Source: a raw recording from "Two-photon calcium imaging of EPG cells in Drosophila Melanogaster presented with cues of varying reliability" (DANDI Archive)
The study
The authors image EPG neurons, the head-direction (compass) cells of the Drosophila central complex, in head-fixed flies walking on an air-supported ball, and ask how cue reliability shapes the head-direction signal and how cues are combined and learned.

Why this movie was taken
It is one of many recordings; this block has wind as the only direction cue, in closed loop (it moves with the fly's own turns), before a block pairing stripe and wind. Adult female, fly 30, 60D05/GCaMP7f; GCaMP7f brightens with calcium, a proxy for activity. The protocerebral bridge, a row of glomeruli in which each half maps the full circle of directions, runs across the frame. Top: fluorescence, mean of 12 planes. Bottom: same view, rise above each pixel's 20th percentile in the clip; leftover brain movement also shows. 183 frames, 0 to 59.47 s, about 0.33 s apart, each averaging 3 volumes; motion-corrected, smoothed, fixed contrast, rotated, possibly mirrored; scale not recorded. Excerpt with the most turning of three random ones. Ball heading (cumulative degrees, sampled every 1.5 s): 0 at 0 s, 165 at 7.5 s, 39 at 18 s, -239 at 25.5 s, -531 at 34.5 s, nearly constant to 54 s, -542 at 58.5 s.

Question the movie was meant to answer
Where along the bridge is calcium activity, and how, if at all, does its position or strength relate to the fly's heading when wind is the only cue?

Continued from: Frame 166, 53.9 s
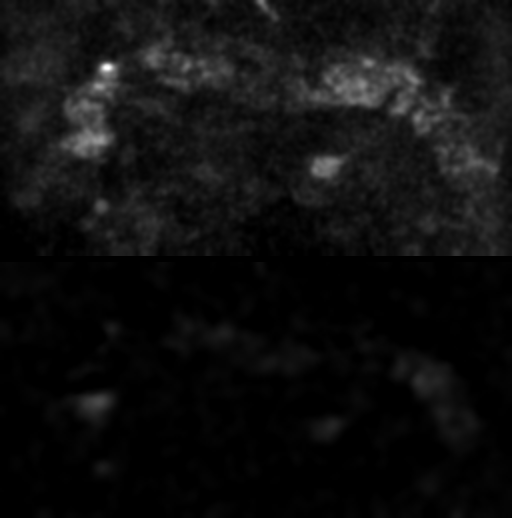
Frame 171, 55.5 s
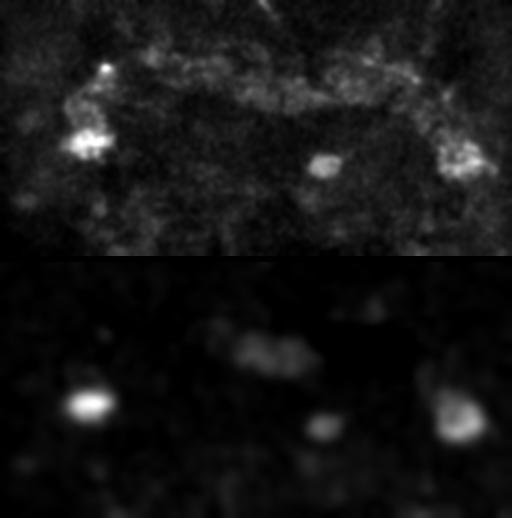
The compass bump returns to strength within about a second, as one compact direction near the map's seam, just as the fly turns again after some 19 s of constant heading. The left half's outermost EPG glomerulus brightens from 54.2 s. On the right, the far-outer glomerulus rises from 54.6 s and takes over from its inner neighbour, while medial activity concentrates around the midline. The right main group falls below its quiet-period level, probably because the renewed bump recruits Delta7-type inhibition of weak activity there, though brain movement may add to this.

This selective pattern far exceeds the off-bridge spot's rise, so brain movement alone cannot explain it. The bump reappears where its residue lay, with no measurable net shift, suggesting that the weak activity retained a direction, although steady wind could have specified it again. A brief rise in the left outermost glomerulus's inner neighbour and the right medial glomeruli at 54.6 s may be an overshoot.

Heading goes from -531 degrees at 54.0 s to -520 at 55.5 s, so a turn of about 10 degrees, or the walking that goes with it, is enough to restore the bump. Its position now fits heading to within a few degrees of the offset held at 12 to 18 s: no lasting drift remains.

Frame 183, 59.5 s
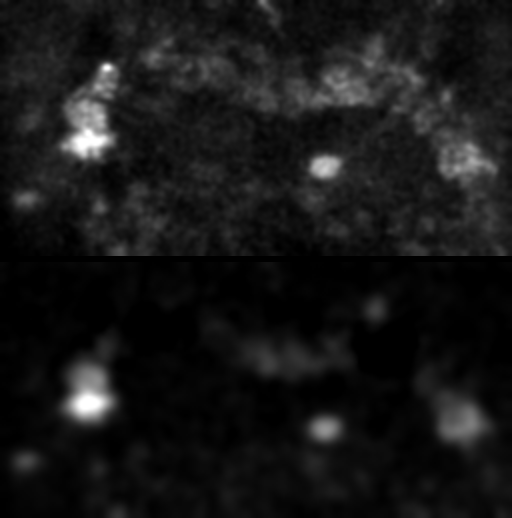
The compass bump holds near the map's seam, then in the last second advances in the old direction. Through 58.2 s both EPG copies mainly waver. By 59.5 s the left outermost glomerulus's inner neighbour brightens clearly, while in the right half the far-outer glomerulus has dimmed and weak medial activity extends into the inner arm. These matched shifts favour a small rotation, perhaps with PEN input: heading falls from -524 degrees at 57.0 s to -542 at 58.5 s, the direction this step requires. The off-bridge spots brighten too, so brain movement may contribute, but it would not readily explain opposite changes in the two outer arms.

At 58.5 s the bump is about 15 to 20 degrees from the position expected from heading, and by 59.5 s it reaches about -540, though the later heading is not given.

Overall, the bump followed heading through nearly two circuits, including two reversals. It fell about 100 degrees behind after each fast turn, recovered within about five seconds and kept no lasting offset drift. It weakened during the long stop, though not during shorter ones. That supports compass tracking with wind available, but cannot separate wind from self-motion.

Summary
EPG neurons store direction as one activity bump on a ring, copied into each half of the bridge. In other work, PEN neurons shift it during turns, inhibition keeps it single and ring neurons supply sensory cues, wind reaching them probably through ER1_b and ER3a_b (PMC9477501); none of these partners is imaged here. At 0 s each half holds one compact active group. By 2.6 s the left copy has passed to the outer arm; the bump steps back at about 6 s and is about three glomeruli from its start by 9 s. From 10.5 s it reverses, nearing its start by 18 s. It continues the same way, crossing the map's seam at about 21 to 24 s and completing one circuit from its 9 s position by about 25 s. Most of a second circuit follows, with a backstep at 28 to 29 s, a stall at 31 to 32 s and a fast sweep at 32.3 to 34.0 s. Once heading becomes constant, the bump dims while creeping across the seam, stays faint from about 43 to 53 s, then recovers in the same place by 55.5 s, as the fly turns again. It advances slightly by 59.5 s.

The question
Largely answered for position, not for wind. Calcium usually occupies one group of neighbouring glomeruli per half, appearing split when it spans the seam. At 45 degrees per glomerulus, both halves follow heading through almost two circuits and through reversals at 3 to 7.5 s and 27 to 30 s. In the first 18 s the delay is about 0.4 s, near what calcium decay would give. In turns near 90 degrees per second the bump is slower and falls about 100 degrees behind (21 and 34.5 s), even allowing for calcium decay, then closes most of the gap in about four to five seconds. The offset at 55.5 to 58.5 s is within about 20 degrees of that at 12 to 18 s, so no lasting drift is seen. Strength is highest at fast turns and falls about tenfold during the 19 s stop, but stays high while heading is flat at 7.5 to 10.5 s, so turning is not required; walking state may matter. Two other flies with wind only also dimmed in long stops, one nearly to baseline and one by about half. Because wind turned with the fly, its contribution cannot be separated from self-motion.

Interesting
1. The bump nearly vanishes, then returns within about 10 degrees, on average, of where its residue lay (40 to 57 s). Weak recurrent activity may preserve direction, or steady wind may re-specify it. Recovery there is fairly certain; the cause is not. Switching wind off, or shifting it, during quiet periods would separate these, with forward walking recorded too.

2. After both fast turns the bump keeps moving toward heading when the fly has slowed or stopped (21 to 25 s and 34.5 to 39 s). Wind could be correcting an under-rotating self-motion estimate, or turn signals may be integrated late. The catch-up is clear, though during the stop uneven calcium decay may exaggerate it; my confidence in wind as its cause is low. Repeated fast turns with wind on or off, and silencing wind-sensitive ring neurons, would test this.

3. The two copies differ in strength as the bump moves: at 15.0 s the right is strong and the left weak, while at 24.8 s the left is stronger. Dividing by resting fluorescence does not remove this, and the small left glomerulus is brightest at rest yet responds least, so uneven labelling alone is not enough. Scaled to its own range, each glomerulus gives matching copies, which suggests a fixed gain per glomerulus. A calcium-independent marker in the same cells, and matched passes in darkness without wind, would separate labelling, optics and physiology.

